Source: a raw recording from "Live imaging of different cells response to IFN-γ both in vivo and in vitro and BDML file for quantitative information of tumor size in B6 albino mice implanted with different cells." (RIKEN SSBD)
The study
Mouse tumour lines carry an interferon sensing probe. Interferon-responsive GAS or ISRE elements drive an mCherry-Akaluc fusion (red fluorescence and bioluminescence); a constitutive PGK promoter drives a nuclear Turquoise-GL reference, not shown here. Cells were imaged in culture and as subcutaneous tumours in mice.

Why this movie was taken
One of five sessions (days 3 to 7) following a single B16F10 melanoma cohort, so not an independent replicate; this is 3 days after implantation in B6 albino mice, anaesthetised for imaging. Upper row: parental cells; lower row: Ifngr1-/- cells (IFN-γ receptor knocked out in the implanted cells, not the hosts). GAS left and ISRE right in each row, probably three mice each (sides inferred). Left panel: lit reference, where strong luminescence can also show. Right: luminescence of the same field, black-red-yellow-white, square-root scale, baseline-subtracted, lightly smoothed, fixed contrast. 111 frames, 30 s apart, 0 to 54.8 min; frames 11-20 are black filler for a pause (4.5 to 9.8 min). AkaLumine-HCl substrate was injected intraperitoneally at about 5 min, inferred to be during the pause; exact time per mouse unknown. Brightness depends on substrate supply, tumour size and depth, as well as reporter level. Nominally 500 µm per pixel (unverified).

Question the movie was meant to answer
Where and when does luminescence appear over the session, how does it change, and does it differ between rows, sides or individual mice?

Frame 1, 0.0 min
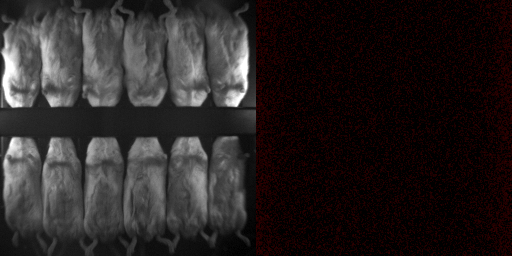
Twelve anaesthetised mice lie with their heads toward a central bar, probably the anaesthetic manifold. Each carries B16F10 melanoma cells implanted three days ago, which report the interferon signalling they receive. Host lymphocytes, at this early stage probably NK cells more than primed T cells, can release IFN-γ. It binds IFNGR1/IFNGR2 on the tumour cell, JAK1 and JAK2 phosphorylate STAT1, and STAT1 dimers bind GAS elements. Type I interferon acts through IFNAR and mainly drives ISRE through STAT1-STAT2-IRF9, although IFN-γ can also reach ISRE, for example through induced IRF1.

In the lower row the tumour cells lack Ifngr1 while the hosts can still make and sense IFN-γ. Losing GAS output there would point to direct IFN-γ sensing by the tumour cells, whereas ISRE could still answer type I interferon.

Either element makes mCherry-Akaluc, which emits light only when AkaLumine, ATP and oxygen reach it. The substrate has not yet been given, and no mouse in either row emits above the noise. This dark state shows negligible background light but says nothing about how much Akaluc the tumours already hold. No tumour is clearly recognisable in the lit reference, so implant size cannot be judged.

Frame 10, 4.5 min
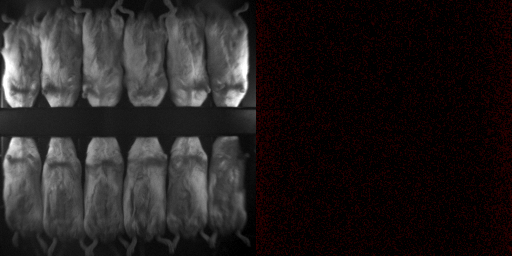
The tumours stay dark in both genotypes and with both reporters for the whole 4.5 minutes before the pause, and the mice lie still, so the system did not visibly change. Without AkaLumine, Akaluc has nothing to oxidise, and any interferon signalling now under way in the melanoma cells remains hidden. The faint speckle spans mice and empty bar alike and is slightly denser toward the field edges, so it is detector noise, not tissue emission.

This steady baseline gives a timing reference. Making new Akaluc requires transcription, translation and folding, which usually takes tens of minutes to hours, whereas substrate injected into the peritoneum can reach the blood and skin within minutes. Light that appears soon after the pause should therefore mostly reveal enzyme accumulated before this session, with its early rise set largely by substrate delivery.

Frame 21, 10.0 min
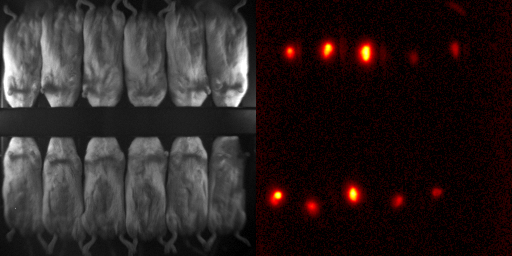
The tumours now emit light because AkaLumine has reached Akaluc they already held. Foci appeared during the pause in ten of twelve mice, five per row, while the rightmost ISRE mouse in each row shows no clear focus. Fur and hind-end posture also differ slightly from before the pause, as expected if the mice were handled for injection. Going from dark to strong light within at most 5.5 minutes fits substrate delivery far better than new transcription and translation, though the rise itself was not recorded.

GAS mice are generally brighter than ISRE mice in both rows. Two of the three Ifngr1-/- GAS tumours glow within the parental GAS range and the second is dimmer than any parental one, so this early light does not require IFN-γ sensing by the tumour cells. Basal promoter activity, or STAT1 or STAT3 activated by other cytokines, probably contributes. Different injection times, uptake, implant size and promoter strength could still hide or mimic genotype and reporter effects, and the two dark mice may simply have received little substrate so far.

Faint bands on neighbouring flanks are probably light reflected from fur, and the faint streak beyond one parental mouse's hind end lies off its body, so it is probably stray light too.

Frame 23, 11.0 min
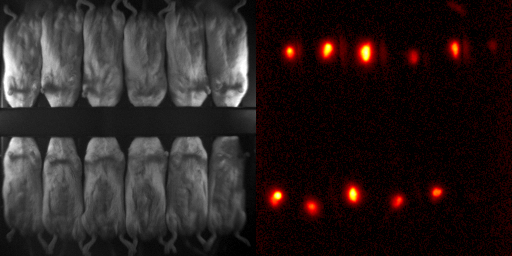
AkaLumine is still reaching all the lit tumours, but far faster in relative terms in the ISRE mice. All three parental ISRE mice brighten from one 30 s frame to the next, the first two by about four- to seven-fold over the minute. The rightmost, dark at 10.0 min, shows a faint focus by 10.5 min that strengthens by 11.0 min. It lies at the flank position where its neighbours' tumours sit and is separate from the reflected band beside it, so it is probably its own tumour. Among Ifngr1-/- ISRE mice, the first more than doubles, the middle one rises about six-fold and the rightmost still shows no clear focus. The GAS tumours rise too, by roughly 15 to 75%, most in the second Ifngr1-/- mouse.

One minute is too short for new interferon-driven Akaluc to explain these rises. The ISRE mice were probably injected later, or absorbed substrate more slowly, so existing enzyme is only now being supplied. The GAS-over-ISRE gap noted at 10.0 min was therefore partly timing: the middle parental ISRE tumour now matches the dimmer parental GAS tumour. Reporter and genotype comparisons should wait until every tumour levels off.

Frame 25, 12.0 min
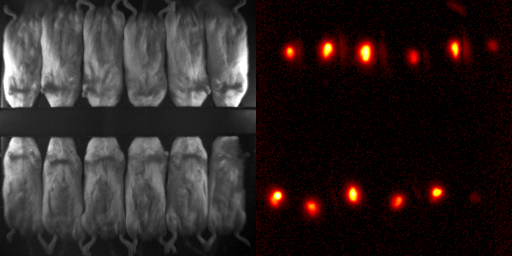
The last dark tumour has now received enough AkaLumine to show its Akaluc, so all twelve mice carry enzyme-containing melanoma cells. The rightmost Ifngr1-/- ISRE mouse shows a faint focus by 11.5 min that is clearer by 12.0 min. It is compact and sits on the mouse's own flank, unlike the reflected bands, so its earlier darkness reflected light below detection rather than absent reporter. It appeared about a minute after its parental counterpart, a lag that injection order, uptake or a small enzyme pool could explain without any genotype effect.

The middle Ifngr1-/- ISRE tumour doubles over this minute and now reaches the range of the Ifngr1-/- GAS tumours. Its first neighbour gains about half again, and the parental ISRE tumours rise by about 70% or more, so substrate is still loading in both genotypes. Mice sharing reporter and genotype nevertheless differ widely, probably in delivery, tumour mass, depth or enzyme content. ISRE output without Ifngr1 could come from type I interferon or basal promoter activity; this light cannot separate them.

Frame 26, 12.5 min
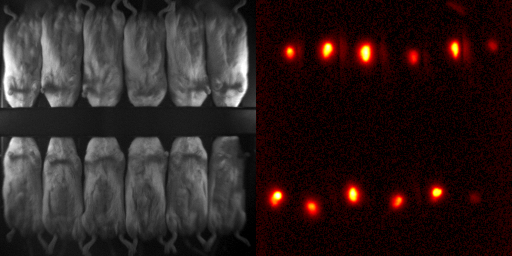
The ISRE tumours are still filling with AkaLumine, even over these 30 seconds. The three parental ISRE tumours gain about 15 to 40%, the first two Ifngr1-/- ISRE tumours nearly 20%, and the weak rightmost Ifngr1-/- one roughly doubles. The GAS tumours gain less: the second Ifngr1-/- mouse about 13%, the others 1 to 7%. The brightest GAS tumours are therefore closer to a balance between AkaLumine arrival and its use and clearance, while the ISRE mice remain on the rising limb.

The weak focus in the rightmost Ifngr1-/- ISRE mouse strengthens at the same flank site, which supports the view that its melanoma cells contain active Akaluc. It and its parental counterpart remain much dimmer than the other tumours, probably because of late or limited substrate, few reporter cells, greater depth or little enzyme. The rise spans both genotypes, so nothing here indicates new interferon signalling or separates them.

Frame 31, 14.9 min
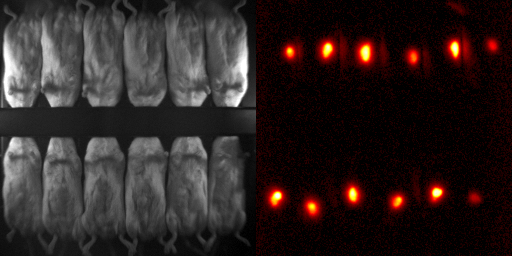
The ISRE tumours are still gaining AkaLumine. Over 2.4 minutes the first two parental ISRE tumours brighten by about 75% and 50%, and the weak rightmost one more than doubles into a clear focus. Its Ifngr1-/- counterpart more than triples but stays the dimmest of the twelve. The other two Ifngr1-/- ISRE tumours gain about half again, as does the second Ifngr1-/- GAS tumour; the remaining GAS tumours gain less than 15%.

This climb in both genotypes fits substrate still moving from the peritoneum through blood into the tumours, where Akaluc already present turns over more of it as the local concentration rises. The second Ifngr1-/- GAS tumour follows the ISRE timing, so slow filling belongs to the mouse more than to the reporter. Late injection or slow absorption probably explains why the weakest mice lag. Newly made enzyme cannot be excluded, but it need not be invoked over so few minutes. The bands beside the middle parental ISRE tumour brighten with it, supporting reflection from the neighbouring flank. Because the GAS-ISRE gap is still narrowing, with that tumour now level with the second parental GAS tumour, reporter strengths cannot yet be compared.

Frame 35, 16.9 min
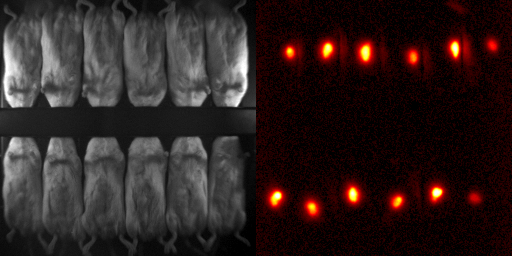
The tumours are now at different stages of AkaLumine supply. Over these two minutes the third parental GAS tumour, the earliest and brightest of the parental row, has begun to fall, by nearly a tenth. Four tumours change by about 5% or less: the first two parental GAS, the middle parental ISRE and the first Ifngr1-/- GAS. The other seven still rise, from about a tenth in four Ifngr1-/- tumours to a quarter and a half in the dimmest parental and Ifngr1-/- ISRE tumours. A late rise in both genotypes fits slow substrate supply to existing Akaluc, and does not require IFN-γ sensing by the tumour cells.

The first Ifngr1-/- ISRE tumour has two adjoining bright centres. The first Ifngr1-/- GAS tumour and the middle Ifngr1-/- ISRE tumour each have a bright lobe toward the head and a dimmer one toward the tail, and the dimmer lobe is gaining on the brighter. Implanted cells probably settled unevenly, and substrate may fill the dimmer lobes later; local differences in depth or reporter level could add to the contrast.

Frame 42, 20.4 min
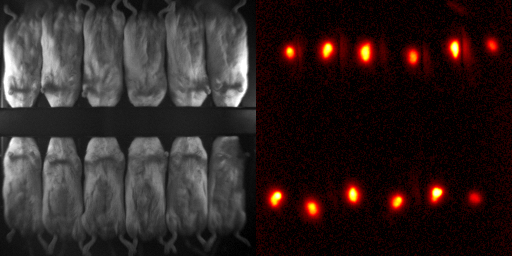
The tumours pass through their peaks one by one; they do not share a steady state. Over 3.5 minutes the third parental GAS tumour loses about 12%, and the second parental, first and third Ifngr1-/- GAS tumours lose 7 to 8%, so AkaLumine there is probably being cleared or used faster than it arrives. The middle ISRE tumour in each row holds. The slow fillers still gain: about 10 to 15% in the second Ifngr1-/- GAS and the first ISRE tumour of each row, and 35 to 40% in the weakest ISRE tumours. In other mice, AkaLumine given into the peritoneum also produced an early peak and a rapid drop, from cells lodged in the lung [PMC8803776].

No single moment therefore compares the mice fairly, but peak heights come closest. Mice sharing reporter and genotype differ more than the rows do: the middle ISRE tumour in each row overlaps the GAS range while its right-hand neighbour stays weak. Average GAS light and average ISRE light are each almost equal in parental and Ifngr1-/- rows, so no requirement for IFN-γ sensing by the tumour cells is evident on day 3, but three mice per group could hide a modest effect.

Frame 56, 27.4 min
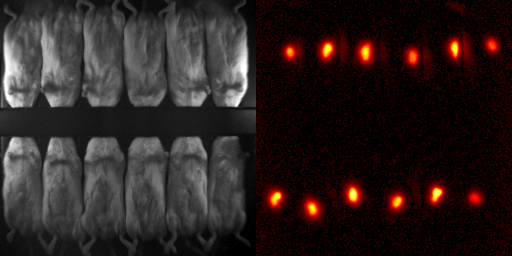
The fade now spreads to more of the bright tumours, because AkaLumine is probably cleared or consumed faster than it arrives. Over seven minutes the middle parental ISRE tumour loses about a third of its light, the third parental and first GAS tumours of both rows about a quarter, and the middle Ifngr1-/- ISRE tumour about a fifth. The second and third Ifngr1-/- GAS tumours hold, and the two dimmest ISRE tumours still gain roughly 15 to 30%.

The fade crosses genotypes and reporters, so it does not point to a loss of IFN-γ signalling. Falling substrate is the simplest explanation, but slower perfusion, lower oxygen or cooling under anaesthesia could contribute. So could wear of the enzyme itself: in cultured cells, firefly luciferase loses activity faster at higher luciferin because turnover inactivates it [PMC5117186]. Rank has shifted, with the third Ifngr1-/- GAS tumour now brightest because it kept its light while the third parental GAS and middle parental ISRE tumours lost theirs. Such a change reflects unequal kinetics and adds no evidence for a genotype effect.

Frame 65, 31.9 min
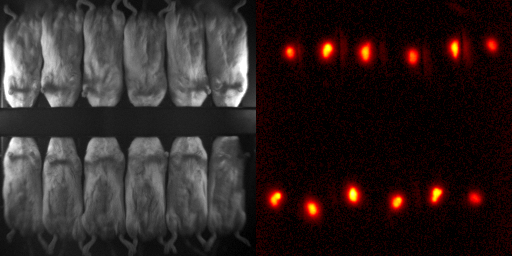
The tumours continue to fade, still consistent with AkaLumine supply falling behind clearance and use. Over 4.5 minutes the third parental GAS and middle Ifngr1-/- ISRE tumours lose about a fifth of their light, and the first GAS tumour in each row and the middle parental ISRE tumour about 15%. The second and third Ifngr1-/- GAS and the first Ifngr1-/- ISRE tumours lose only about 5 to 7%. The losses are smooth and well above the frame-to-frame flicker of about 2%. No tumour drops suddenly, as an abrupt loss of perfusion might cause, and none brightens clearly.

Fast and slow faders occur in both rows, so the fade rate follows the individual mouse or implant rather than Ifngr1, and should not be read as IFN-γ signalling shutting off. Injection time, absorption, perfusion and enzyme wear could all differ between mice. The dimmest parental ISRE tumour has now begun to fall, while its Ifngr1-/- counterpart holds; both stay weak, so a short delivery delay alone explains them less well. Fewer reporter cells, greater depth, less enzyme or a smaller absorbed dose become more likely. GAS output still overlaps between genotypes.

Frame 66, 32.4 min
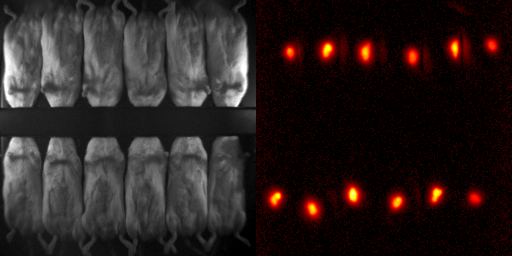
The tumours did not visibly change over these 30 seconds. All twelve keep their brightness and rank, and small differences in the bright cores stay within the flicker between frames. The fade described at 31.9 min is evidently slow enough that one step cannot resolve it, as expected if AkaLumine falls gradually while the Akaluc pool changes little. An abrupt failure of perfusion or oxygen supply would probably have dimmed a tumour visibly.

The mice also hold their posture, so a shift of the tumour relative to the camera is unlikely to be masking a real change in emission. The weakest ISRE tumour in each row remains weak. With no divergence between parental and Ifngr1-/- tumours, this interval adds nothing about IFN-γ sensing, and it is too short to show whether the decline is continuing or pausing.

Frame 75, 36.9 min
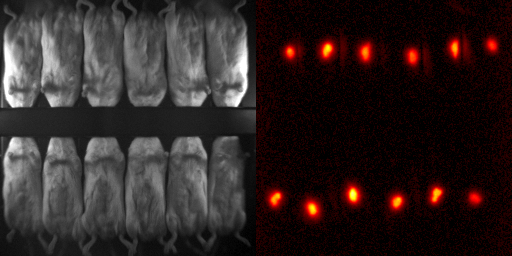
The tumours keep fading, at rates that now differ strongly between mice. Over 4.5 minutes the third parental GAS tumour loses nearly 30% of its light, the middle parental ISRE tumour a quarter, and the first Ifngr1-/- GAS and middle Ifngr1-/- ISRE tumours about a fifth. The second Ifngr1-/- GAS tumour hardly changes and the third, the brightest, loses about 7%. The third parental GAS tumour now looks no brighter than the middle parental ISRE tumour, so the reporters overlap further.

Two Ifngr1-/- implants also fade unevenly within themselves. In the first GAS tumour the head-side lobe, once the brighter, sinks to or below its tail-side neighbour, and in the middle ISRE tumour the same shift is nearly complete. A fall in blood AkaLumine alone would tend to dim both lobes in proportion. Each lobe probably fills and empties at its own rate, through local perfusion or diffusion, or the busier lobe uses up substrate or wears out its Akaluc sooner. The mice do not move, so this is not a change of view.

Both genotypes contain fast faders, which argues against a specific loss of IFN-γ signalling. Of the weakest ISRE tumours, the parental one falls by about a tenth and the Ifngr1-/- one holds.

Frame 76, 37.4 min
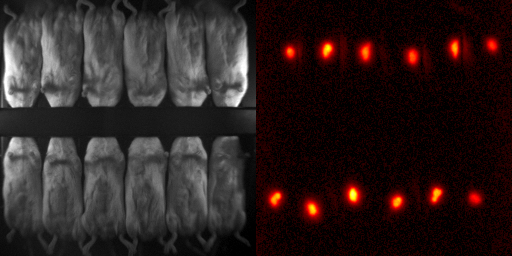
The tumours did not visibly change over these 30 seconds. All twelve keep their brightness and rank, including the third parental GAS tumour, which lost the most intense core over the previous 4.5 minutes. Its small difference from the last frame is no larger than the flicker. Its fade has therefore not sped up into a sudden drop, which still fits AkaLumine falling slowly around an Akaluc pool that changes little. One step cannot show whether the decline continues or pauses.

The mice keep their positions, and slight differences in fur shading over the head and shoulders are probably breathing or small lighting changes, too small to suggest that a tumour has moved relative to the camera. Parental and Ifngr1-/- tumours behave alike here, so the interval adds nothing about IFN-γ sensing.

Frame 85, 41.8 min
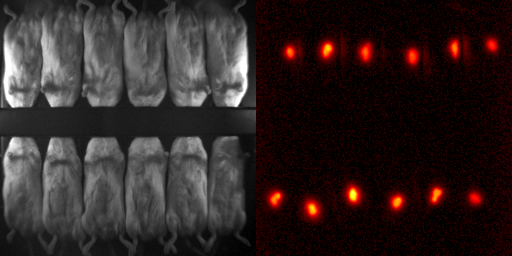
The tumours continue to fade in both rows. Over 4.4 minutes the third parental GAS and middle parental ISRE tumours lose about a fifth of their light, and the second parental GAS, first Ifngr1-/- GAS and middle Ifngr1-/- ISRE tumours about 13 to 16%. The second and third Ifngr1-/- GAS tumours lose only 4 to 9%, so the brightest still keeps a strong core. Each step is near the flicker, but the drift over the interval is clear.

Fast and slow faders again occur in both genotypes, so the difference looks like substrate kinetics in each mouse or implant more than an effect of Ifngr1. In the middle Ifngr1-/- ISRE tumour the head-side lobe keeps dimming faster than the tail-side one, and the two are now about equal. Uniform AkaLumine loss does not explain that; local perfusion, local substrate use or enzyme wear probably adds to it. The weakest parental ISRE tumour slips by less than a tenth and its Ifngr1-/- counterpart barely changes. GAS output still overlaps between genotypes.

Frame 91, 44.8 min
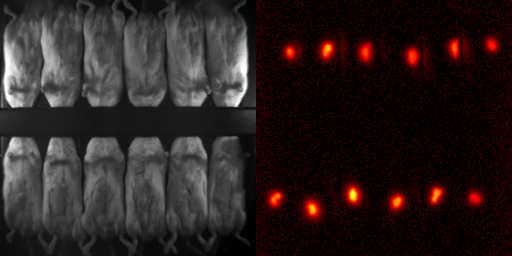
The tumours keep fading, as expected if AkaLumine is still being cleared and used faster than it arrives. Over three minutes most lose about 5 to 14% of their light, the first GAS tumour in each row most. The first parental ISRE tumour shows no clear loss, and the weakest ISRE tumours slip by about 5%. In the middle Ifngr1-/- ISRE tumour the tail-side lobe now slightly outshines the head-side lobe that dominated earlier, because the latter has emptied faster.

With the fade further along, the Ifngr1-/- GAS tumours now tend to look brighter than the parental ones, although the groups still overlap. This is the opposite of what would be expected if IFN-γ sensing by the tumour cells supplied most of the light. It should not be read as knockout cells signalling more: the two rows had almost equal average GAS light near 17 to 20 min, so the gap comes from unequal fading, to which clearance, perfusion, absorbed dose and enzyme wear could each contribute with three mice per group. The comparison depends on when in the session it is made.

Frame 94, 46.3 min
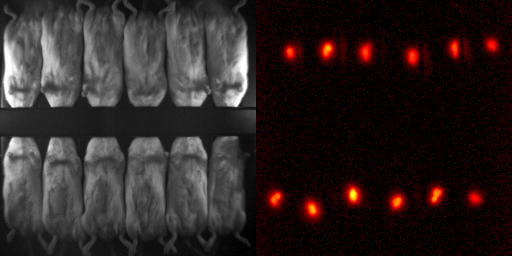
The tumours change little over these 90 seconds. Eleven slip by about 1 to 5%, close to the flicker between frames but all in the downward direction, and the middle parental ISRE tumour, one of the fastest faders, reads about a tenth lower. The slow loss of AkaLumine, or of working Akaluc, therefore continues, and no tumour shows the collapse that lost perfusion or oxygen might cause.

About 40 minutes have probably passed since injection, long enough for melanoma cells to make some new Akaluc. No tumour in either genotype brightens, so there is no sign of a net gain in light-producing enzyme, but this is not proof of a fixed pool: modest new synthesis could be offset by falling substrate. The interval adds nothing about IFN-γ sensing by the tumour cells.

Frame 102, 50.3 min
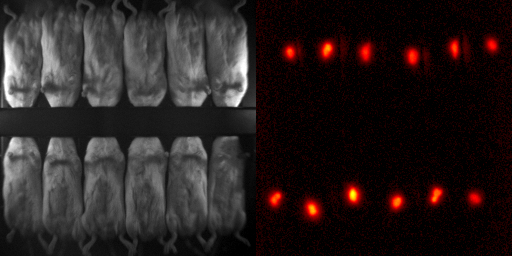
The tumours continue to fade, which still fits AkaLumine being cleared and used faster than it arrives. Over four minutes the third parental GAS and middle Ifngr1-/- ISRE tumours lose about 16 to 18% of their light, and the second parental GAS, first Ifngr1-/- GAS and first Ifngr1-/- ISRE tumours about 11 to 13%. The first parental and second Ifngr1-/- GAS tumours lose only about 3%. Each step is within the flicker, so only the whole interval shows the decline, and no tumour brightens or drops suddenly.

Both of the weakest ISRE tumours, which filled last, are now falling too, by roughly 8 to 10%. Their gap to the brighter tumours has narrowed since the peak because they filled later and have so far lost a smaller share. The brightness gap between tumours thus still depends partly on substrate kinetics, not only on enzyme content. The fade spans both reporters and both genotypes, giving no sign of a change in interferon signalling or of a requirement for Ifngr1.

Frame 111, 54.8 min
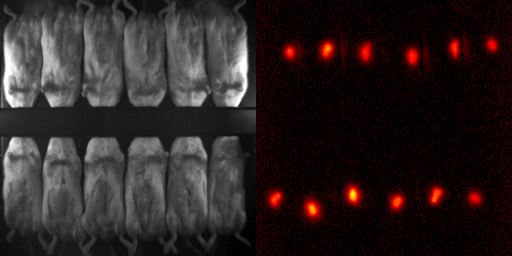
The tumours end the session still fading, with enough AkaLumine left, probably 45 to 50 minutes after injection, to keep all twelve glowing. Over these 4.5 minutes eleven lose about 7 to 16% of their light, including the weakest ISRE tumours; only the second Ifngr1-/- GAS tumour holds. The losses since each tumour's peak are large, though the square-root display softens them: the third parental GAS tumour keeps about a sixth of its peak and the middle parental ISRE tumour about a fifth, whereas the second Ifngr1-/- GAS and the weakest Ifngr1-/- ISRE tumours keep two-thirds to three-quarters.

Across the session, a rise within minutes, staggered peaks and an uneven fade fit substrate passing through an Akaluc pool built before imaging. The exchange of dominance between lobes of two Ifngr1-/- implants shows that local supply, substrate use or enzyme wear also matters. No late net gain suggests new interferon-driven enzyme. Ifngr1-/- GAS tumours match parental ones near the peak and tend to finish brighter because two of them fade slowly, so this early light shows no requirement for IFN-γ sensing by the tumour cells. Basal promoter activity or other cytokines could supply it. A difference could still emerge on later days if primed T cells release more IFN-γ.

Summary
In these melanoma cells, interferon-responsive GAS or ISRE elements drive Akaluc, which emits light only when AkaLumine, ATP and oxygen reach it. All twelve tumours were dark from 0 to 4.5 min, before substrate. When imaging resumed at 10.0 min, ten were glowing. The rightmost parental and Ifngr1-/- ISRE tumours appeared at about 10.5 and 11.5 min. The tumours then peaked one by one, from about 15 min in the second and third parental GAS mice to about 30 min in the weakest ISRE mice. By 54.8 min they kept from about a sixth (third parental GAS) to three-quarters (weakest Ifngr1-/- ISRE) of their peak light.

A rise within minutes, staggered peaks and a fade fit AkaLumine arriving and clearing around Akaluc made before the session. Perfusion, oxygen, temperature, product inhibition or enzyme wear could also shape the fade; in cultured cells, firefly luciferase is inactivated faster at higher luciferin [PMC5117186]. New interferon-driven enzyme was neither needed to explain the curves nor excluded.

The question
The movie answers where and when clearly: one flank site per mouse, dark through 4.5 min, ten lit by 10.0 min and all twelve by 12.0 min. The onset in the first ten was hidden by the pause.

It answers the comparisons only partly. GAS tumours were generally brighter early, but much of that gap was slow filling of the ISRE mice, and the reporters overlapped from about 15 min. In the day-4 session of this cohort the first ISRE mouse in each row already glowed strongly when imaging resumed, so its lag here is not a fixed property of the reporter. Parental and Ifngr1-/- rows had almost equal average GAS light, and nearly equal average ISRE light, near 17 to 20 min. The late excess in Ifngr1-/- GAS tumours came from unequal fading. IFN-γ sensing by tumour cells was therefore not required for light. Mice within a group varied widely, so with probably three per group and uncontrolled delivery, a modest genotype effect remains possible.

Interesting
1. Ifngr1-/- GAS tumours emit strongly throughout. Basal promoter activity, or STATs activated by other cytokines, may set a high floor on day 3. The light is clear; its cause is uncertain. Test it with Stat1-/- and mutated-GAS reporter cells, IFNAR blockade, and normalisation to the Turquoise-GL reference.

2. Tumours fade at very different rates: from 32 to 55 min light halves in about 15 min in the third parental GAS and middle parental ISRE mice, but in over 50 min in the second Ifngr1-/- GAS mouse. Tumours with higher peaks tended to fade faster, in both genotypes. Clearance, perfusion, substrate use or enzyme wear may differ. I am confident of the pattern, not the cause. Test it with timed intravenous substrate, a second dose after the fade, a constitutive Akaluc control and perfusion imaging.

3. In the first Ifngr1-/- GAS and middle Ifngr1-/- ISRE mice, a bright head-side lobe dominates early, but the dimmer tail-side lobe overtakes it by about 37 and 45 min. The lobes probably fill and empty separately, or the brighter one exhausts substrate or enzyme sooner. The pattern is clear in mice that lie still. Test it by sectioning for mCherry, Turquoise-GL and vessels, and with a second substrate dose.

